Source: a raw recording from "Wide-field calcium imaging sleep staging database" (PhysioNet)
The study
A collection of GCaMP recordings from 12 mice at 16.81 Hz, divided into 10 s epochs that the authors scored as wake, NREM sleep, REM sleep or artefact, so that cortical activity can be related to sleep-wake state.

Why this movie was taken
It is one minute of one recording of many, selected to hold a change of state if there was one, not for what it shows; it may be uneventful. The authors scored all six 10 s epochs as awake. It shows live widefield calcium imaging of the whole dorsal cortex of mouse Ms10, as processed by the authors; single cells are not resolved. Front of the brain appears to be up. Grey level reports GCaMP signal change: mid-grey is baseline, white +3.4%, black -3.4%, one contrast throughout. Outside the brain is also black, so black alone is ambiguous. The whole-brain mean appears to have been removed, so shared slow waves are hidden and regions can look opposed. There are 504 frames over 0 to 60 s (about 0.12 s apart), each the mean of 2, enlarged 4-fold. Scale, GCaMP line and any stimulus are not stated.

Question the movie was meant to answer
How does the calcium signal vary across the dorsal cortex and over this minute, and does its pattern change between epochs?

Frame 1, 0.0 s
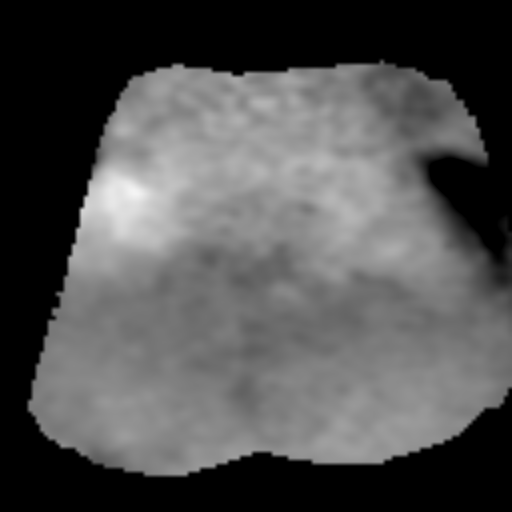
The dorsal cortex of an awake mouse is being filmed: both hemispheres meet at the midline, with frontal and motor areas at the front, somatosensory areas at the sides, retrosplenial cortex along the posterior midline and visual areas at the back. When neurons fire, calcium enters through voltage-gated channels and binds GCaMP, so each point pools spiking and dendritic and axonal activity from many cells, smoothed by the sensor's kinetics and possibly tinged by blood absorption. In other head-fixed mice, facial movements during wakefulness go with raised calcium in somatosensory and motor cortex [PMC9653484], whereas NREM sleep brings slow waves across much of the cortex. The question is whether this pattern shifts over a minute scored entirely as awake.

At this moment activity is regional: one hemisphere has a strong focus in anterolateral cortex, probably face or whisker somatosensory territory, while the frontal half sits slightly above the posterior half. Because the whole-brain mean is removed, the dimmer posterior cortex may be only relatively less active. The matching territory in the other hemisphere is raised only about a third as much (0.9% against 2.5%), and its lateral edge is black, beyond -3.4%. A drop that deep and sharp-edged is more likely an obstruction, movement or vascular artefact than neuronal silence, but one frame cannot settle this.

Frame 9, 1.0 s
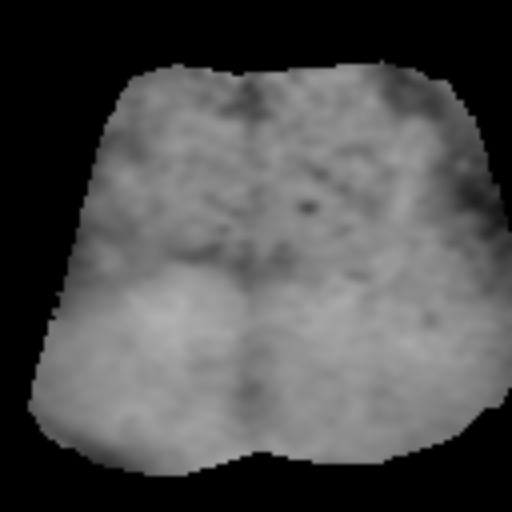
The anterolateral burst becomes fully bilateral and then ends, so the cortex shifts within a second from relatively strong sensorimotor activity to stronger parietal activity. The original focus weakens by 0.4 s and holds near 1.9% at 0.5 s, just as the mirror territory, already modestly raised, peaks at a similar 1.8%. The first focus then fades faster, the partner outlasts it briefly, and both are at baseline by 1.0 s. This fits a short, two-sided face or whisker movement engaging both somatosensory cortices, probably coordinated through shared brainstem drive and callosal axons, but no behaviour is shown.

As the foci collapse, parietal cortex swings from about -0.4% to +0.9% beside the midline in the hemisphere of the first focus and slightly less in the other, with visual cortex rising more weakly. Mean removal could produce part of that rise, so it need not be a wave travelling backward. The black lateral edge shrinks within a few tenths of a second, too fast for a typical blood-volume recovery, favouring movement or obstruction. It may have partly hidden the partner focus earlier.

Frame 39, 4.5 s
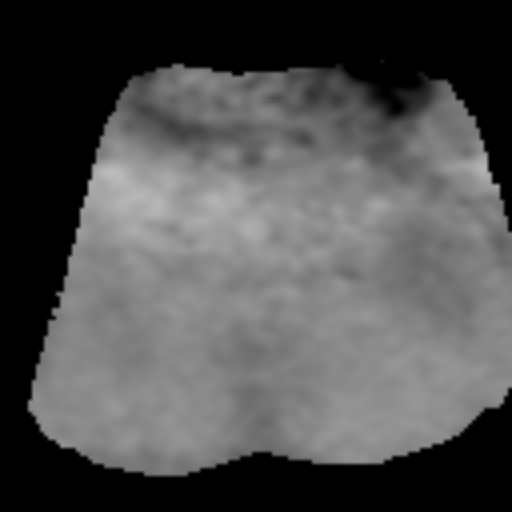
Activity moves forward, then the front-to-back pattern partly reverses, so regional patterns turn over within seconds without any change in the wake score. By 1.6 s frontal cortex brightens on both sides, and a focus appears in anterolateral frontal cortex of the hemisphere that held the later partner. It strengthens and extends toward the lateral edge by 2.1 s, stays bright at 2.7 s and has largely faded by 3.3 s. Outlasting the first burst, it may reflect orofacial or forelimb motor activity, with recurrent and thalamic input sustaining the firing, though no movement is shown.

By 4.5 s frontal cortex is relatively low, while a band across sensorimotor cortex is higher, mainly in the opposite hemisphere. The frontal edge beyond the faded focus turns black. Delayed blood inflow could darken cortex on this timescale, but the depth, edge position and offset from the focus also suit movement or obstruction. Posterior cortex drifts toward baseline, perhaps partly through mean removal.

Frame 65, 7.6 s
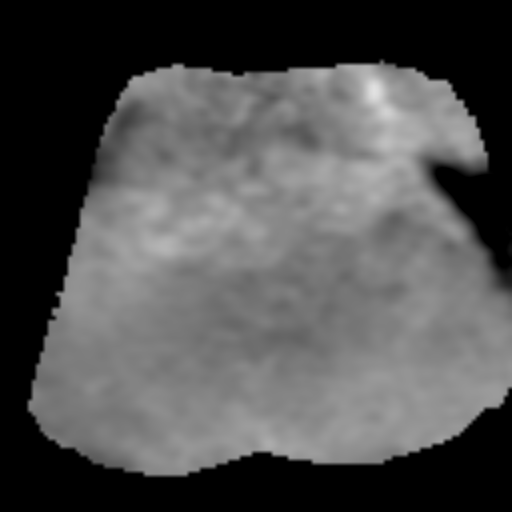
Frontal cortex recovers slowly from its relative dip, then a short sensorimotor burst fires on both sides and collapses. The dip is bilateral and deepest around 5.0 to 5.7 s. By 7.2 s it has nearly gone opposite the earlier frontal focus but still stands near -0.8% on the focus side; this slow, uneven recovery suits delayed blood outflow or gradually resuming firing. The sensorimotor band becomes more two-sided at 5.0 s and then softens, while visual cortex in the hemisphere of the frontal focus stays higher, a bias that mean removal alone cannot create.

At 7.4 to 7.5 s lateral and medial sensorimotor cortex brighten in both hemispheres, more strongly opposite the frontal focus (1.4% laterally), as parietal cortex dips slightly. In the same tenth of a second the lateral edge, darkening gradually since about 5 s, turns into a sharp black wedge, so the mouse is probably moving. By 7.6 s the opposite lateral arm has dropped by almost 1% in about 0.1 s, faster than GCaMP normally decays, and a narrow frontal streak brightens on the wedge side. The streak may be orofacial or forelimb motor firing, but both sudden changes could be partly movement artefact.

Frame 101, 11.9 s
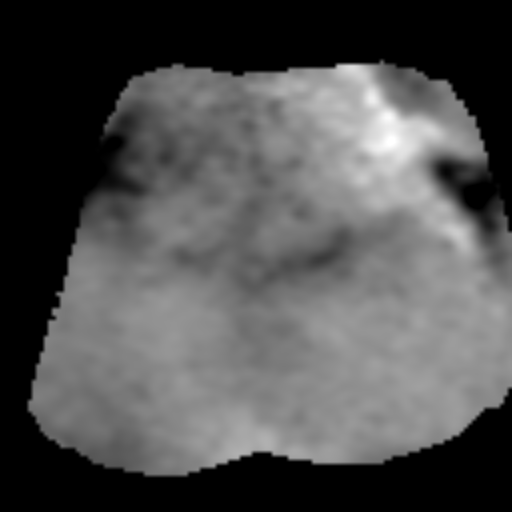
Activity shifts to parietal cortex, the cortex passes through a quiet spell, and then another sensorimotor burst begins. From 8.0 to 8.9 s parietal cortex rises on both sides, to about 0.8% opposite the wedge and 0.6% on its side, as lateral cortex opposite falls below baseline; mean removal may add to this exchange. The frontal streak and wedge weaken or vanish by 9.1 s, and regional differences stay small through 10.5 s, with no abrupt change at the 10 s epoch boundary.

At 10.9 s the wedge returns abruptly, together with frontal brightening and a flash near the midline of the medial band. Parietal cortex then dips on both sides and both lateral sensorimotor cortices brighten, peaking at 11.2 to 11.3 s and stronger on the wedge side (1.8% against 1.0%). The order is therefore frontal, sensorimotor, then frontal again: by 11.9 s wedge-side frontal activity is intense and extends laterally. The mouse is probably making intermittent movements, with motor drive and sensory feedback recruiting different areas.

Lateral cortex opposite the wedge meanwhile plunges from +0.3% to -1.7% in about 0.4 s. That is too fast for blood or GCaMP decay alone, so movement probably shapes this moment and could exaggerate the adjacent frontal signal. A thin, curved dark band near the parietal midline may be a vessel whose blood absorption is incompletely corrected.

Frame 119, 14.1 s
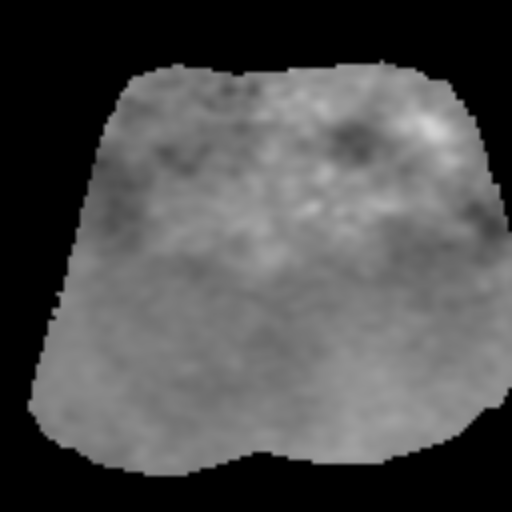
The frontal burst ends but leaves a small, sustained focus. The intense signal on the wedge side roughly halves by 12.6 s and is largely gone by 13.4 s, while a compact anterolateral frontal patch stays bright, only weakening, through 14.1 s. It outlasts the wedge, so the same brief artefact is unlikely to explain it fully. Continued firing, perhaps for orofacial motor control, is plausible, though slow GCaMP decay may contribute.

From about 13.4 s a rounded patch just medial to this focus, on the flank of the former burst, dims and deepens to about -1%. A delay of roughly 1.5 s suits incompletely corrected blood inflow after the burst; local inhibition is also possible. Lateral cortex opposite, including the territory of the first face or whisker focus, also stays low, recovering gradually from -1.7% to -0.8% after the wedge has gone. Blood or reduced firing may therefore sustain a dip that movement seemed to start.

By 14.1 s medial sensorimotor cortex brightens while posterior cortex nears baseline, a shift mean removal may exaggerate. The curved parietal band fades within about a second, so it was not a fixed vessel shadow, though transient vascular absorption remains possible.

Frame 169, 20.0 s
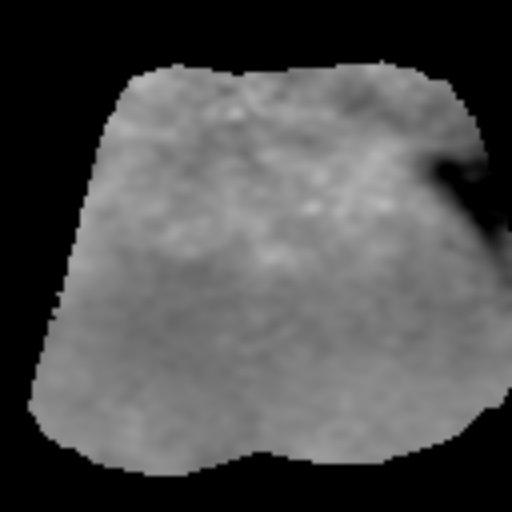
Activity passes from frontal and sensorimotor cortex to posterior cortex and back within about six seconds, at a much lower level than the earlier bursts. The frontal focus spreads and weakens by 16.1 s while both sensorimotor cortices brighten, laterally more on the wedge side. The dim frontal patch largely fades by then, a lifetime of two to three seconds that fits a blood-volume response, though prolonged inhibition remains possible.

At 17.1 s parietal cortex rises on both sides, but visual cortex rises mainly in the wedge-side hemisphere, while the posterior midline stays lower. This could be a visual or arousal-related shift; mean removal may inflate it but cannot create the one-sided visual bias, and the superior sagittal sinus could darken the midline. By 20.0 s the anterior half is again higher, including the opposite lateral cortex, which had been dim.

The wedge deepens at 17.1 s, recovers, darkens briefly again near 18.3 s, then becomes large and sharp at 20.0 s without an intense neighbouring burst. That supports obstruction or movement and shows the artefact need not create frontal brightening.

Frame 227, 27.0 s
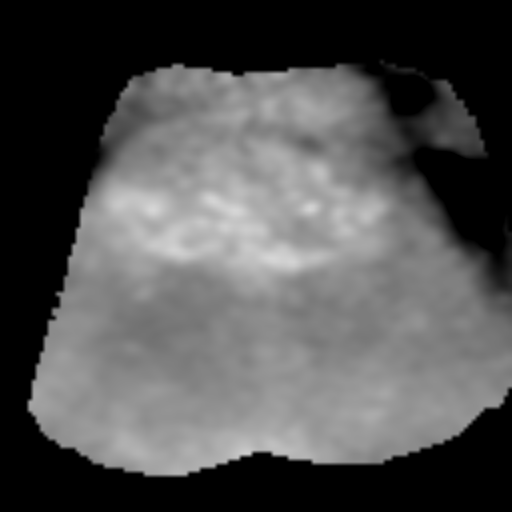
Sensorimotor cortex fires a short burst, falls quiet, and then recruits a strong band on both sides. From 21.3 to 22.2 s lateral and medial sensorimotor cortex brighten in both hemispheres, more strongly on the wedge side (about 1.6% against 1.0% laterally), while parietal cortex dips mainly opposite. Frontal cortex on the wedge side rises briefly near 23.5 s, and regional differences are small by 24.5 s. The mouse probably makes a brief face, whisker or forelimb movement first.

The medial band starts rising near 25 s and by 27.0 s is strong and spans both hemispheres, about 1.6% opposite the wedge and 1.0% on its side, with a fairly sharp rear border against parietal cortex. Its medial emphasis suggests limb and trunk somatosensory and motor cortex, as in a postural or stepping movement, through sensory feedback and motor drive. No behaviour is shown. Parietal cortex, dim at 25.8 s, has returned to baseline when the band is strongest, so the two do not simply oppose each other.

The wedge, large until about 22.5 s, shrinks, then expands to its largest size between 26.6 and 27.0 s, reaching the frontal edge. The band was already rising while the wedge was a faint streak, so the artefact did not start it. Its black area would lift the rest of the cortex through mean removal by perhaps 0.2%, far less than the band's rise.

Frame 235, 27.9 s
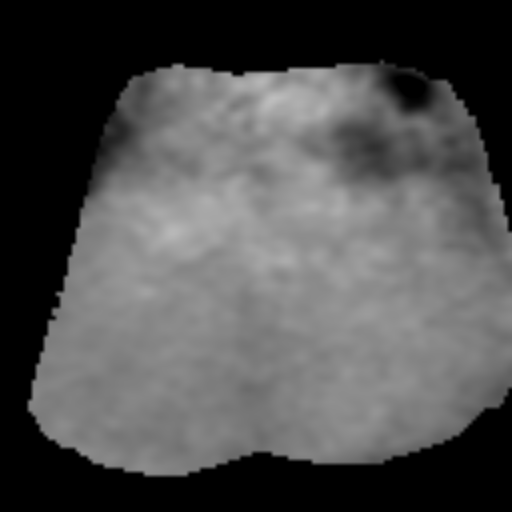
The bilateral sensorimotor burst winds down, its lateral arms first. Within about a second the opposite lateral arm falls from 1.3% to 0.3%, whereas the medial band still keeps about 60% of its peak at 27.9 s, so firing is slowing or calcium is still being cleared there. The part bridging the midline weakens by 27.3 s, leaving a focus in each hemisphere, and the wedge-side focus flares slightly at 27.4 s. The two hemispheres probably follow a shared movement-related drive with somewhat independent local firing. Parietal cortex rises on both sides to 0.3 to 0.45% from 27.6 s as the band falls, though mean removal may contribute.

The band fades substantially while the wedge stays large and sharp, until 27.6 s, so the two are separable. The wedge then almost vanishes within 0.3 s, again favouring obstruction or movement. The posterior margin dims before the wedge leaves, so the wedge's effect on the mean did not by itself keep it bright.

As the wedge clears, a rounded frontal patch beside it deepens, resembling the one near 13.4 s. With no strong frontal burst visible beforehand, local blood inflow is less secure here; inhibition or residual movement artefact could contribute. Medial frontal cortex stays modestly elevated.

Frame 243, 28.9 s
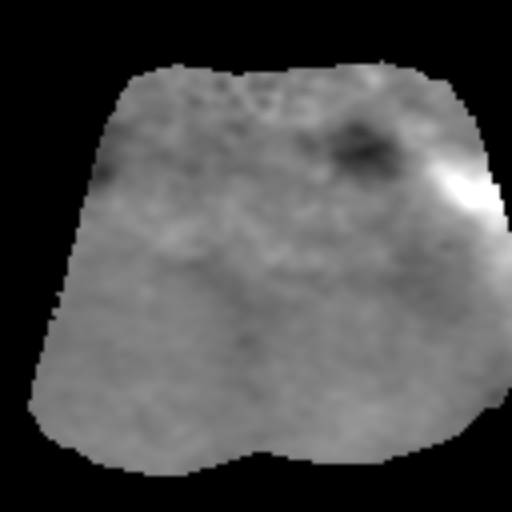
The bilateral sensorimotor burst dies away to near baseline by 28.8 s, and a bright strip takes over in far-lateral cortex on the wedge side. The strip emerges by 28.3 s, strengthens steadily and saturates by 28.7 s, with weaker signal extending back along the edge. This is probably mouth or face somatosensory territory, where whisker, jaw or tongue feedback could drive firing, and a build-up over several tenths of a second suits accumulating calcium. But nearly 90% of the strip lies on the cortex the wedge had just covered, and in another recording of this mouse the same patch also turns both black and bright. Movement or a filtering rebound after that deep dip is therefore at least as likely as firing. The opposite side shows no match.

The rounded frontal patch deepens until about 28.6 s and then persists. Because it outlasts the wedge and the clearing black spot at the frontal edge, residual artefact becomes less likely; blood inflow or local inhibition fits better. It predates the lateral strip, so that strip did not trigger it.

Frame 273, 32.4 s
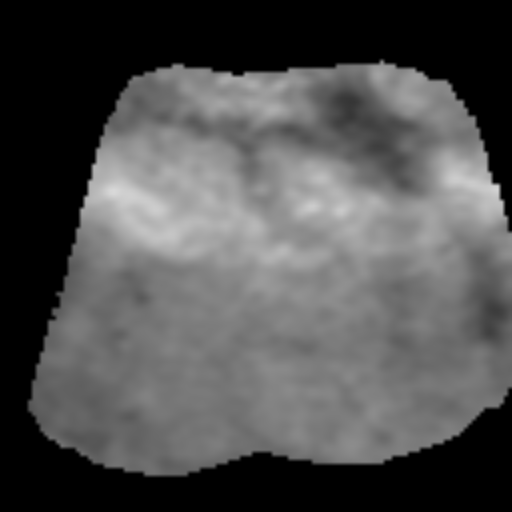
The sensorimotor cortex stays quiet for about a second and a half, then builds another bilateral burst, with no lasting change of pattern across the 30 s epoch boundary. The medial band is near baseline from 29.0 to 30.5 s, then rises first and more strongly opposite the wedge, reaching 1.2% there and 0.8% on the wedge side by 32.4 s. Lateral cortex opposite joins by 31.3 s and continues to strengthen. Shared movement-related drive probably recruits the two sides unequally.

The bright far-lateral strip on the wedge side gives way to a ragged black spot at 29.3 to 29.5 s, too deep and local for GCaMP decay. It is bright again by 30.0 s, well before the sensorimotor burst starts, peaks near 31 s and declines while the burst grows. It keeps to the wedge's footprint, so face or mouth firing is possible but an artefact or filtering rebound is at least as likely.

The rounded frontal patch weakens to about a third of its depth by 30.7 s, then a broader frontal dip grows on the wedge side alongside the burst. Its early onset makes delayed blood inflow a less complete explanation; inhibition or mean removal could contribute. Thin dark lines at the front and midline suggest residual vessel absorption.

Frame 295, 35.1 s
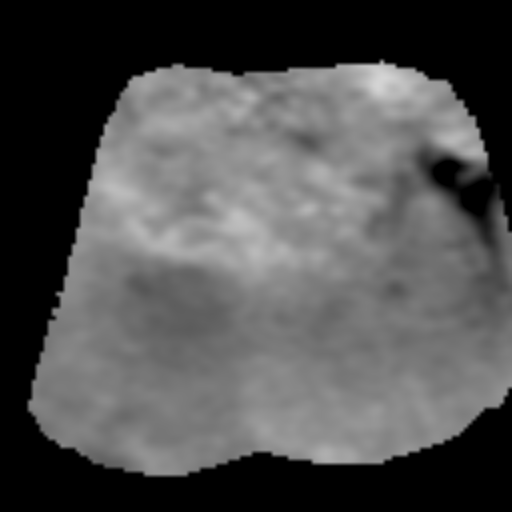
The sensorimotor burst ends within about a second, activity passes briefly to parietal cortex on both sides, and a weaker burst then begins. The wedge-side far-lateral signal gives way to a dark strip by 32.9 s, too abrupt for GCaMP decay alone, so movement probably contributes. The opposite lateral arm fades more gradually, by 33.8 s. Meanwhile parietal cortex swings from about -0.7% to +0.6% opposite the wedge and from -0.3% to +0.9% on its side, peaks near 33.9 s and subsides by 34.6 s. This may be sensorimotor integration after the movement, or a release from inhibition; mean removal could supply part of a rise shared by both hemispheres, but not the higher peak on the wedge side.

The broad frontal dip outlasts the burst and lifts only by 35.1 s. Blood inflow could sustain it, perhaps after inhibition or mean removal started it.

By 35.1 s medial sensorimotor cortex brightens again, mainly opposite the wedge, with a dim parietal patch just behind it, as at 32.9 s. Such a local dip suggests surround inhibition or blood, not mean removal alone. The wedge reappears as sharp black spots, so the mouse is probably moving again.

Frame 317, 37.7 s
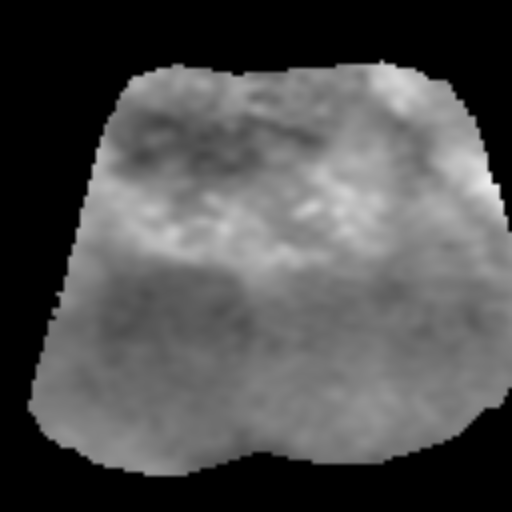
The weak sensorimotor burst dies within about half a second, and a stronger one replaces it after a roughly one-second lull. By 36.4 s firing is rising again near the midline, and by 36.9 s the band crosses both hemispheres. It starts stronger opposite the wedge, then the wedge-side medial cortex catches up by 37.7 s. A shared movement-related drive probably recruits the two sides slightly out of step.

The far-lateral signal on the wedge side climbs smoothly from 36.0 s, soon after the wedge has cleared and somewhat ahead of the band, and stays bright from 36.9 s. Most of it lies on the wedge's footprint, so it could be mouth or face firing or an artefact rebound, and its timing does not decide between them.

Frontal cortex opposite the wedge dims from 36.9 s and deepens, while parietal cortex is already dimming on both sides at 36.4 s, later mostly opposite the wedge, where it reaches about -1% at 37.6 s. Mean removal cannot explain that asymmetry, and such early onset fits local inhibition better than delayed blood inflow, which could still deepen the dips.

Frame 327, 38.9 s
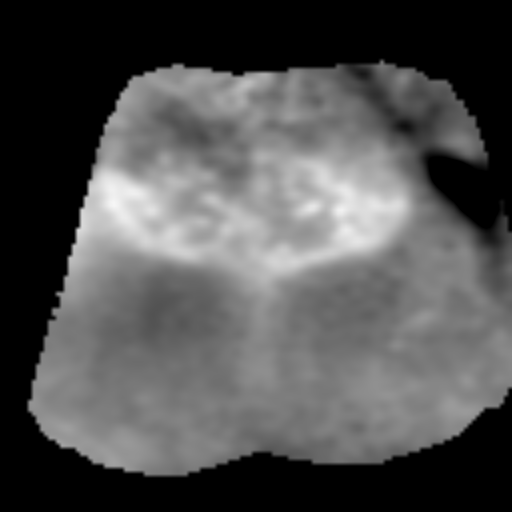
The sensorimotor burst gets a second, stronger push, led by its lateral arms. Between 37.7 and 38.4 s the lateral arms soften on both sides while the medial band keeps edging up to about 1%. At 38.7 s face or whisker territory then jumps to about 2% on both sides within a quarter of a second, and by 38.9 s the whole band is strong and nearly symmetrical, reaching the lateral edge opposite the wedge. Its sharp rear border probably follows the edge of limb and trunk somatosensory cortex, as if another movement had renewed motor drive and sensory feedback.

The wedge-side far-lateral signal fades by 38.3 s, before the wedge appears as a streak at 38.5 s and blackens by 38.7 s. Its decline is therefore not simply masking. The push coincides with the wedge, so the mouse is probably moving again.

Parietal cortex recovers by about half a percent while the lateral arms soften, although the medial band is still rising, and dims again on both sides as the arms jump, with the retrosplenial midline between staying brighter. Parietal dimming thus follows the lateral arms more closely than the medial band. Its speed favours rapid inhibition over slow blood inflow, though mean removal may contribute. The frontal dip instead lifts partly as the band grows, so it probably has a different cause, perhaps blood.

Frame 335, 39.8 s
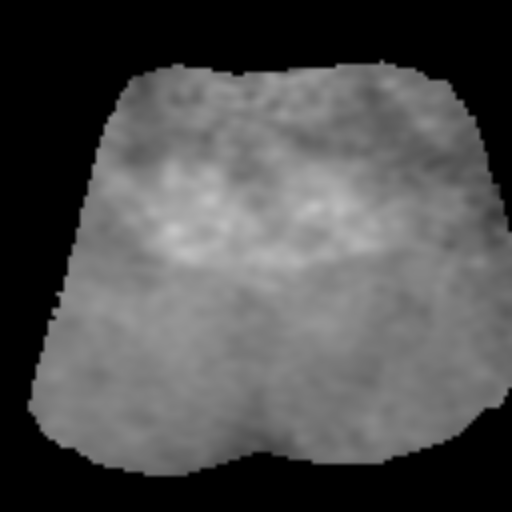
The second push ends in the lateral arms but not at the midline. Face or whisker territory falls from about 2% to 0.3% on both sides between 38.9 and 39.7 s, steeply at first, whereas the medial band declines slowly and still holds about 1.0% opposite the wedge and 0.8% on its side at 39.8 s, as high as in the burst before the push. Face or whisker territory has probably disengaged while limb and trunk areas keep firing, though lingering calcium adds to the medial signal.

The parietal dips lift at 39.2 s, in step with the fall of the lateral arms, are gone by 39.4 s and turn into a slight rise, to about 0.4% opposite the wedge. Such rapid recovery again suits released inhibition or mean removal better than blood. A dark patch at the posterior midline, already present, is deepest at 39.0 s and then eases, possibly reflecting blood in large midline veins.

The wedge outlasts the drop of the lateral arms, shrinking only after 39.2 s and nearly vanishing by 39.8 s. The arms were therefore already fading while the artefact was at full size, so the two are separable.

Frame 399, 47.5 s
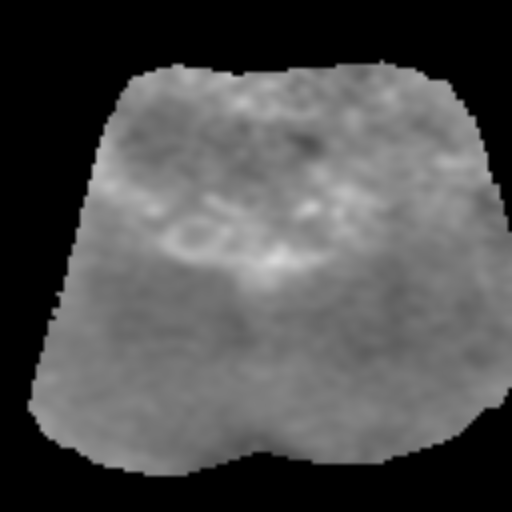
Sensorimotor cortex stays engaged through this whole interval, with no break at the 40 s boundary. The medial band never falls below about 0.4% on average, peaks at 43.7 s together with both lateral arms and a new wedge, weakens by 46.2 s and strengthens again by 47.5 s. The mouse is probably making repeated or prolonged limb and trunk movements. Its bright spots and rings recur in the same places at every peak, suggesting fixed features such as vessels or uneven GCaMP expression, or possibly fixed functional patches, modulating a broader signal.

Parietal cortex does not mirror the band here. It dims at 41.2 s, mainly on the wedge side, at 45.3 s on both sides and again at 47.5 s, around small sensorimotor pulses, but only slightly at the strongest peak, and it rises at 46.3 s as the lateral arms fall. Inhibition, mean removal or movement may each contribute. The persistently dark posterior midline may reflect venous blood.

Wedge-side frontolateral cortex flares by 41.2 s, soon after the wedge has cleared, then gives way to sharp black patches by 43.7 s that clear by 47.5 s; orofacial firing, rebound and movement artefact may overlap. Frontal dimming shifts from the wedge side to mainly the opposite side, so mean removal cannot explain it alone.

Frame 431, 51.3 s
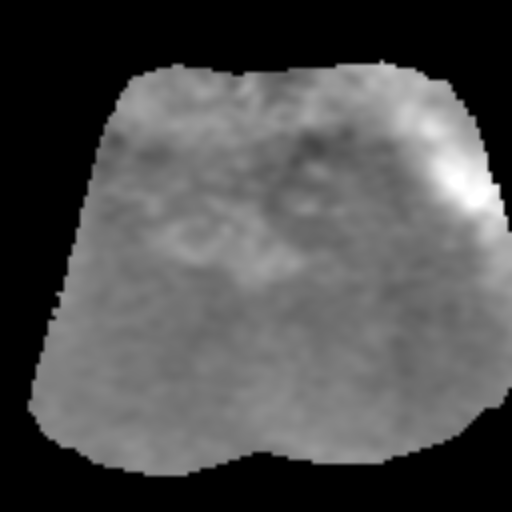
The long sensorimotor engagement ends, leaving a bright strip of uncertain origin in far-lateral cortex on the wedge side. The medial band stays strong on both sides through 49.4 s, after a short pulse at 49.2 s that again reaches the lateral edge opposite the wedge while parietal cortex dims beside a brighter midline, as in the 38.9 s push. The band then fades across the 50 s boundary. By 51.3 s only the side opposite the wedge remains slightly elevated and the wedge side has fallen to about -0.4%, so the two hemispheres probably lose their shared movement drive unevenly.

The wedge is large at 49.4 and 50.0 s. By 50.7 s the bright strip replaces it, saturating by 51.3 s. Mouth or face feedback could drive such firing, but most of the strip lies on the wedge's footprint, so a filtering rebound or movement is at least as likely.

The dark posterior midline clears between 48.8 and 49.4 s, in step with the wedge's return. That is rather fast for venous blood, which weakens my earlier explanation; movement may contribute.

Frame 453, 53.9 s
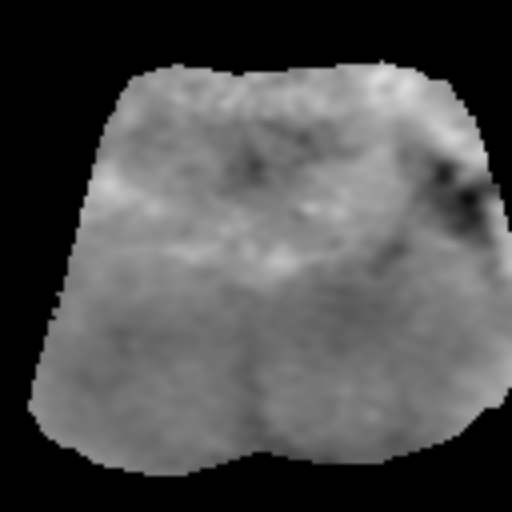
Bilateral sensorimotor cortex gradually re-engages while the wedge-side far-lateral signal dies away. That strip fades over about two seconds, retreating toward the margin before giving way to black patches between 53.4 and 53.9 s. Its slow decline suits dwindling mouth or face firing and calcium clearance, but a filtering rebound could also decay smoothly. The final plunge is too fast and deep for GCaMP decay, so the mouse probably moves again.

The medial band strengthens modestly from 51.8 s, first opposite the wedge, with the wedge side catching up by 53.4 s. Lateral cortex opposite joins by 52.6 s, so shared movement drive again seems to recruit the hemispheres unequally. Parietal cortex dims on both sides, to about -0.9% opposite the wedge near 53.0 s, the hemisphere leading the re-engagement; local inhibition could explain that match better than mean removal. Medial frontal cortex dims as the band grows, most near 52.6 s, then partly recovers while the band persists; local inhibition or blood could contribute.

At 53.9 s a dark posterior midline extends forward within half a second, alongside the black patches, which favours movement over venous blood.

